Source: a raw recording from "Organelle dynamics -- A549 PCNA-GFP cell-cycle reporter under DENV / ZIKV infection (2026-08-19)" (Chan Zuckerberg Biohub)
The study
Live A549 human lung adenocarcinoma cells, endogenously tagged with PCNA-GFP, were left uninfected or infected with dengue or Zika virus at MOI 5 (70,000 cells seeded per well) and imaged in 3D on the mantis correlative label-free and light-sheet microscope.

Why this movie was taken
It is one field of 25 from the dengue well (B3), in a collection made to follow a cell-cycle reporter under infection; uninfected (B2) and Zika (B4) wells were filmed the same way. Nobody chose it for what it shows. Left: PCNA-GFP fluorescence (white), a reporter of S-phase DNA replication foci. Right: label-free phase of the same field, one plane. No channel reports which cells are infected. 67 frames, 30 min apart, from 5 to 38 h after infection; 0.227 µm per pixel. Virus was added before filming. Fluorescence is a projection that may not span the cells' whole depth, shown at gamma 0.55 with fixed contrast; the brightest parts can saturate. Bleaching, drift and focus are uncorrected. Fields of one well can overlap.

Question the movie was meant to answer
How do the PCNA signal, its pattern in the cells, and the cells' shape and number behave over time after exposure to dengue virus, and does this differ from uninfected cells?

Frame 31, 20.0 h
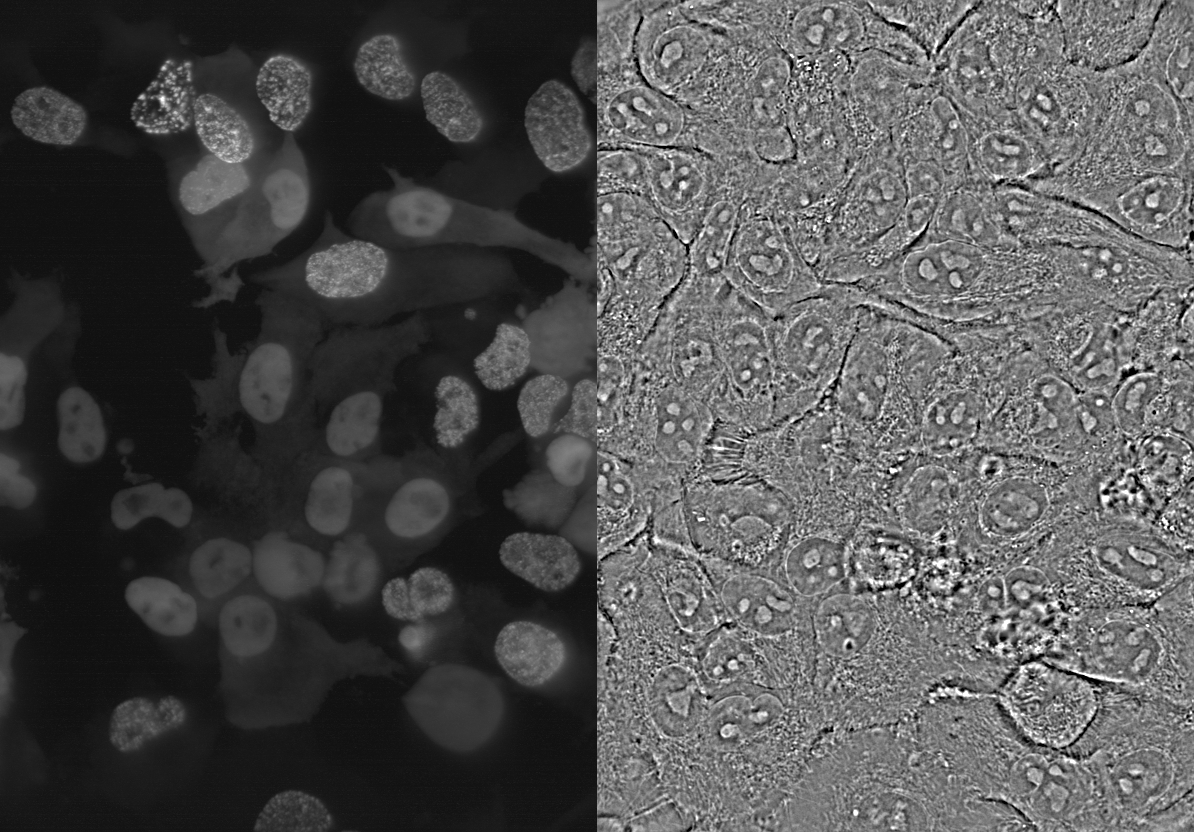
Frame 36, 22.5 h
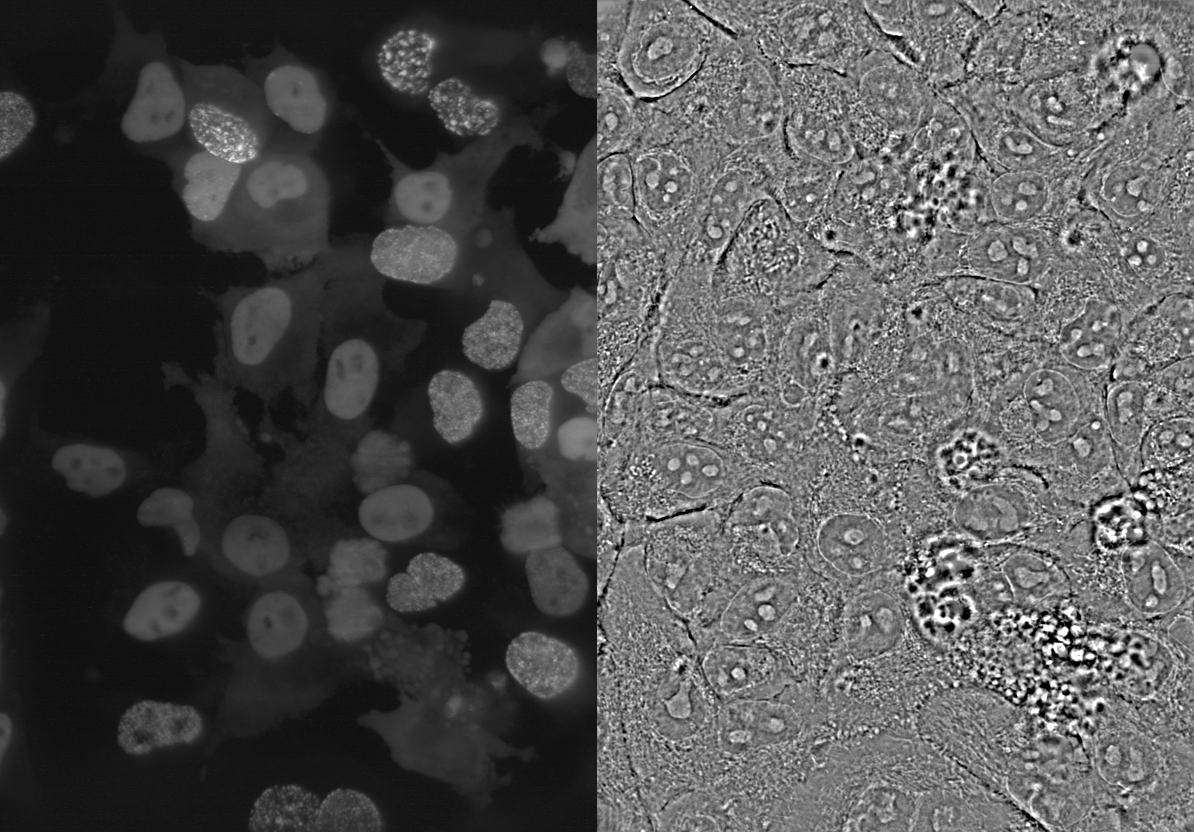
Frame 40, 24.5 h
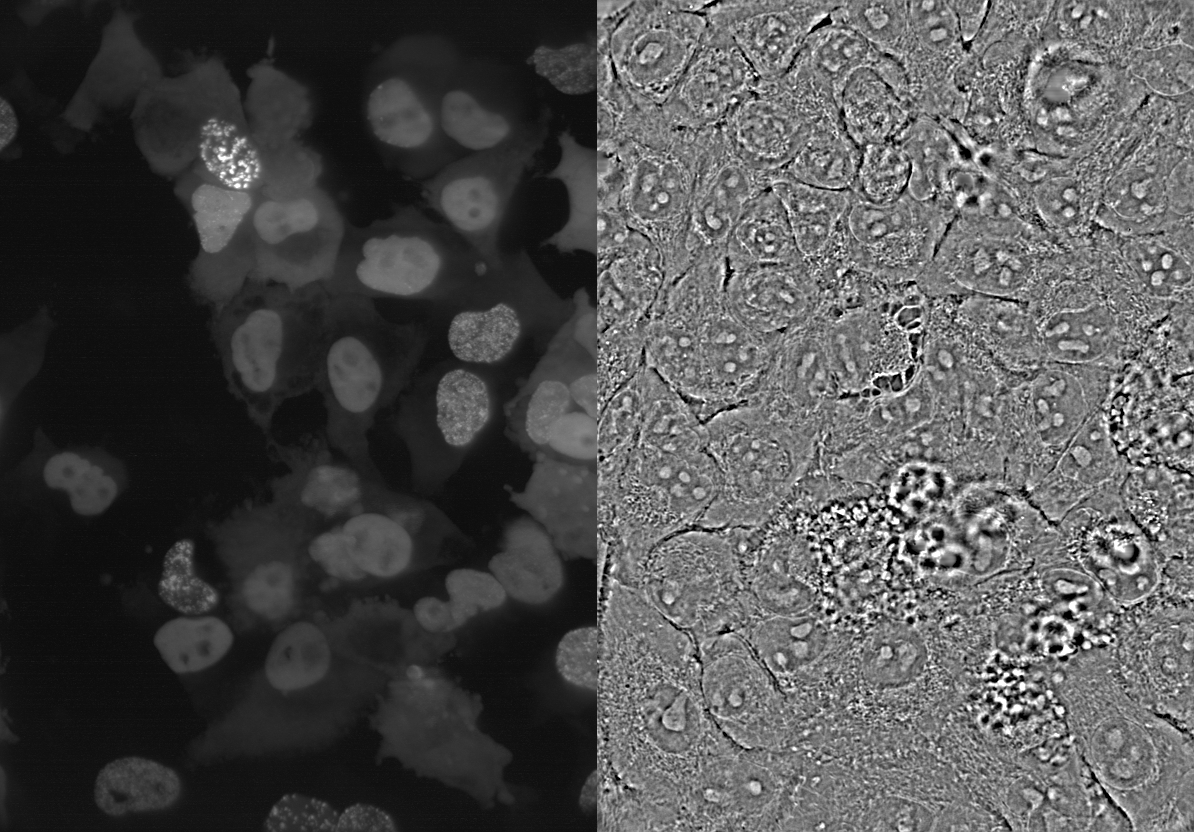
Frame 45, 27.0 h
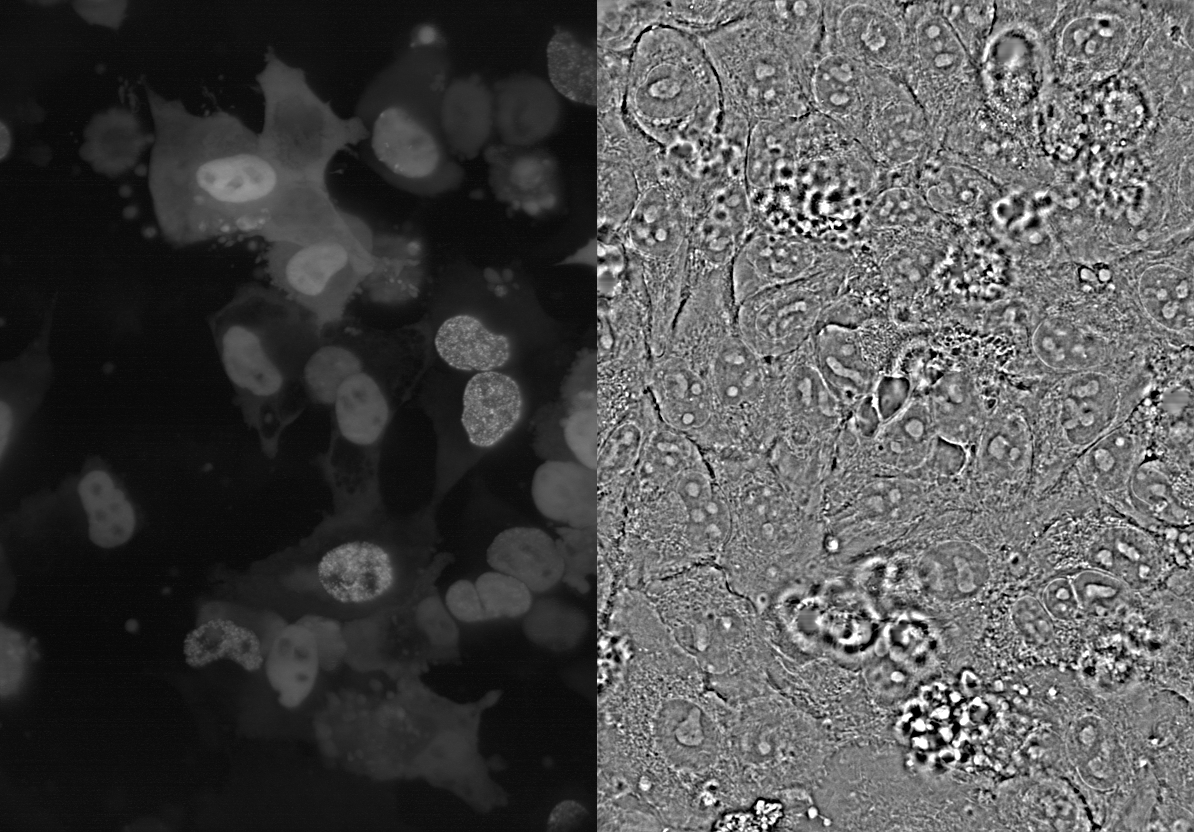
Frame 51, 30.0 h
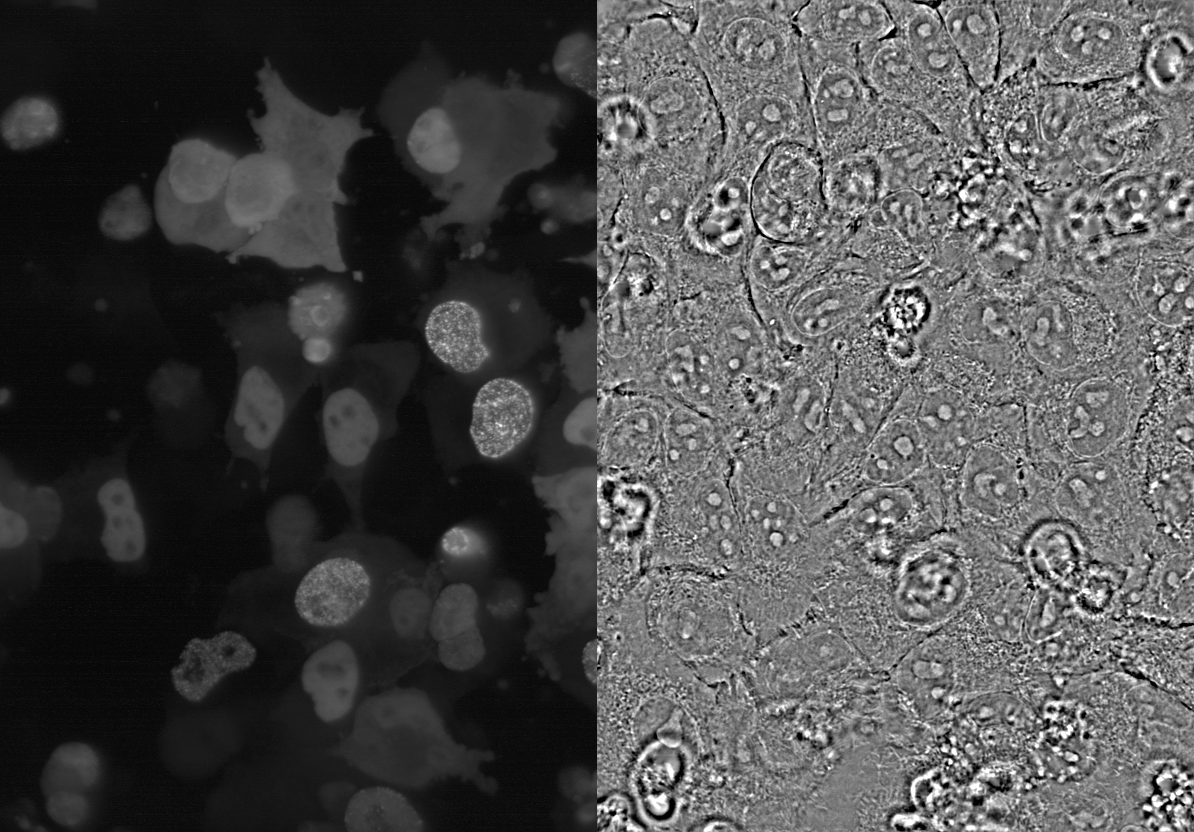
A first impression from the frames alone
Living cells keep PCNA spread through the whole cell for many hours after mitosis. Seen: after mitoses from about 19 h on, cells respread and show nuclei or nucleoli in phase, yet PCNA stays in the cytoplasm. The group near the top is still like this at 38 h, about 9 h after its last division at 29 h. Earlier divisions mostly refilled nuclei within about 1 h. Known: dengue lowers several nucleoporins in Huh7 cells by 24 h [PMC7354628]. Inference: import, envelope sealing or retention fails when nuclei reassemble, so mitosis may expose a hidden import defect. Uninfected fields contain occasional similar cells, so the open question is whether dengue increases the frequency or duration.

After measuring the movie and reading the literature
Late-dividing dengue-exposed cells barely refill their nuclei
In one dengue-exposed field, 5 of 6 daughters from three late divisions had no excess of the replication protein PCNA in their rebuilt nuclei about 4 to 6 hours after dividing, against 0 of 8 daughters measured in uninfected fields; whether those cells were infected, or simply failing, is untested.

First, the limits. The tests that would decide a viral cause (per-cell infection, an import reporter, envelope stains, z-stacks, a blinded census) cannot be run on this movie. What follows concerns selected, unblinded divisions, one well per condition.

When a cell divides its nuclear envelope opens and PCNA floods the cell; afterwards the daughters pull it back. Early divisions in this dengue-exposed field did so: nucleus/cytoplasm ratios were 1.3-1.6 by 1.75 h and 1.7-4.2 by about 3-4 h. Three late divisions, at 24, 26.5 and 28.5 h, did not: 5 of 6 daughters were at or below 1.0 when first measured about 4-6 h after division. The uninfected count was 0 of 8 daughters from six divisions, including 0 of 6 from four late ones. Phase images show nuclei with nucleoli in the 26.5 h pair. One of these daughters measured 0.66 at 11 h and its sister 1.0; a daughter of the 28.5 h division measured 0.86 at 9 h.

Several results cut against a stronger claim. Radial profiles through the 26.5 h right daughter are flat, so its low ratio depends on where cytoplasm was sampled; I keep lack of nuclear excess, not lasting exclusion. One 24 h daughter was 1.2 by 4 h and the other hovered at 1.0-1.3 later. The right-edge cell named by the first reader had a visible nucleus by frame 33, and one cell of the top group refilled. The other dengue field held a pair near 1 at 4.75 h that reached 1.5. A late Zika division refilled quickly by eye. Uninfected pairs can also begin excluded, one reaching only 1.1-1.3 at 7.75 h, and none was measured later. An uninfected body stayed diffuse about 13 h, apparently without a nucleus. A Zika cell not seen to divide may also have lost contrast (weak).

Projection could contribute: cytoplasm above a thin nucleus pushes ratios toward 1, and compact cells are worst. It does not by itself explain dark ovals coinciding with phase nuclei.

The mother of the 28.5 h pair held PCNA in its nucleus (2.9) just before dividing, which makes a division-gated defect attractive. The nearest opened paper, PMC7354628, shows nucleoporin loss in dengue-infected Huh-7 cells, without division timing. Seen: delayed refilling in three late divisions of one field. Untested: the cause. I judge stress on natural variation most likely (about 52%), a viral reassembly defect about 25%, early death about 15%. The record reports nothing on this.

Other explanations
1. Virus-linked defect in nuclei rebuilt after mitosis: about 25%. For: the mother of the frame-48 pair had N/C 2.9 at 27.5 h and undivided neighbours keep nuclear PCNA to 35-38 h, early divisions recover, and dengue lowers nucleoporins in Huh-7. Against: infection of these cells unknown; the other dengue pair recovers; late Zika division recovers; a named dengue example (right edge) recovers. Import, sealing and retention cannot be told apart.

2. Pre-apoptotic loss of compartmentalisation: about 15%. For: blebbing margins at the end; granular frame-48 left daughter. Also, a Zika cell not seen to divide went from 2.6 to 1.45 between 28.5 and 37.5 h while shrinking (automated box including neighbours, weak), which speaks against mitosis being required. Against: the signal is dispersed from division onward and the frame-44 pair stays spread for about 10 h.

3. Projection or overlap: about 8%. Cytoplasm above or below a thin nucleus pulls N/C toward 1, and disc choice matters. Dark ovals matching phase nuclei argue against pure overlap where they exist. No z-stack was available to test it.

4. Body without a nucleus: explains an uninfected case (B2_0026, frame-17 division, diffuse about 13 h with no visible phase nucleus, then blebbing), not dengue cells with nucleoli. It was left out of the uninfected count; if it did hold an unseen nucleus, it would count as a long uninfected case against my reading.

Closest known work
Nearest: PMC7354628 (opened at keyword passages): dengue and Zika lower or redistribute nucleoporins and distend the nuclear envelope in Huh-7 at MOI 3 by 24 h. Same: virus family and time. Differs: fixed cells, other cell line; the passages seen do not test post-mitotic import or PCNA. What would be left as new: the timing relative to division in living cells, if a viral cause were shown.

PMC3966871 (opened at passages): proteomics of DENV-2-infected A549; importin-alpha2 (KPNA2) fell to about 0.6 of mock; no protein was found to decrease significantly in the nucleus while increasing in the cytoplasm. Same: cell line and virus. Differs: bulk, no division timing.

PMC5464964 (opened at passages): endogenous mRuby-PCNA spreads to the cytoplasm at envelope breakdown and nuclear level stays low for 8-10 h after mitosis. Differs: uninfected; low level is not lack of nuclear excess.

PMC11311332 (opened at passages): PCNA as a phase marker in HeLa Kyoto; import recovery not addressed there.

PMC11379398 (abstract only): Drosophila nuclear reassembly failure triggers apoptosis; no virus.

PMC7184752 (abstract only): apoptotic caspases make the envelope leaky; supports the death rival.

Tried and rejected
- Duplicate frames or gross bleaching: rejected.
- Right-edge cell as an example: rejected; nucleus visible by frame 33.
- Whole top group dispersed: rejected; one nucleus refills.
- True exclusion lasting to 11 h in the frame-44 pair: not upheld; radial profiles are flat, so only lack of accumulation is kept.
- Gridded crops for B2_0053, B3_0121 and Zika were not shown (picture limit): B3_0121 discs come from ungridded crops, B2_0053 and Zika were judged by eye.
- Discarded discs: right-edge frame 36, and the frame-45 mother control (cytoplasm disc on background).
- Tests the causal claim needs and that could not be run here: infection stain, NLS reporter, lamin and nucleoporin stain, z-stacks. Not done: blinded census of all divisions, uninfected daughters beyond +7.75 h.

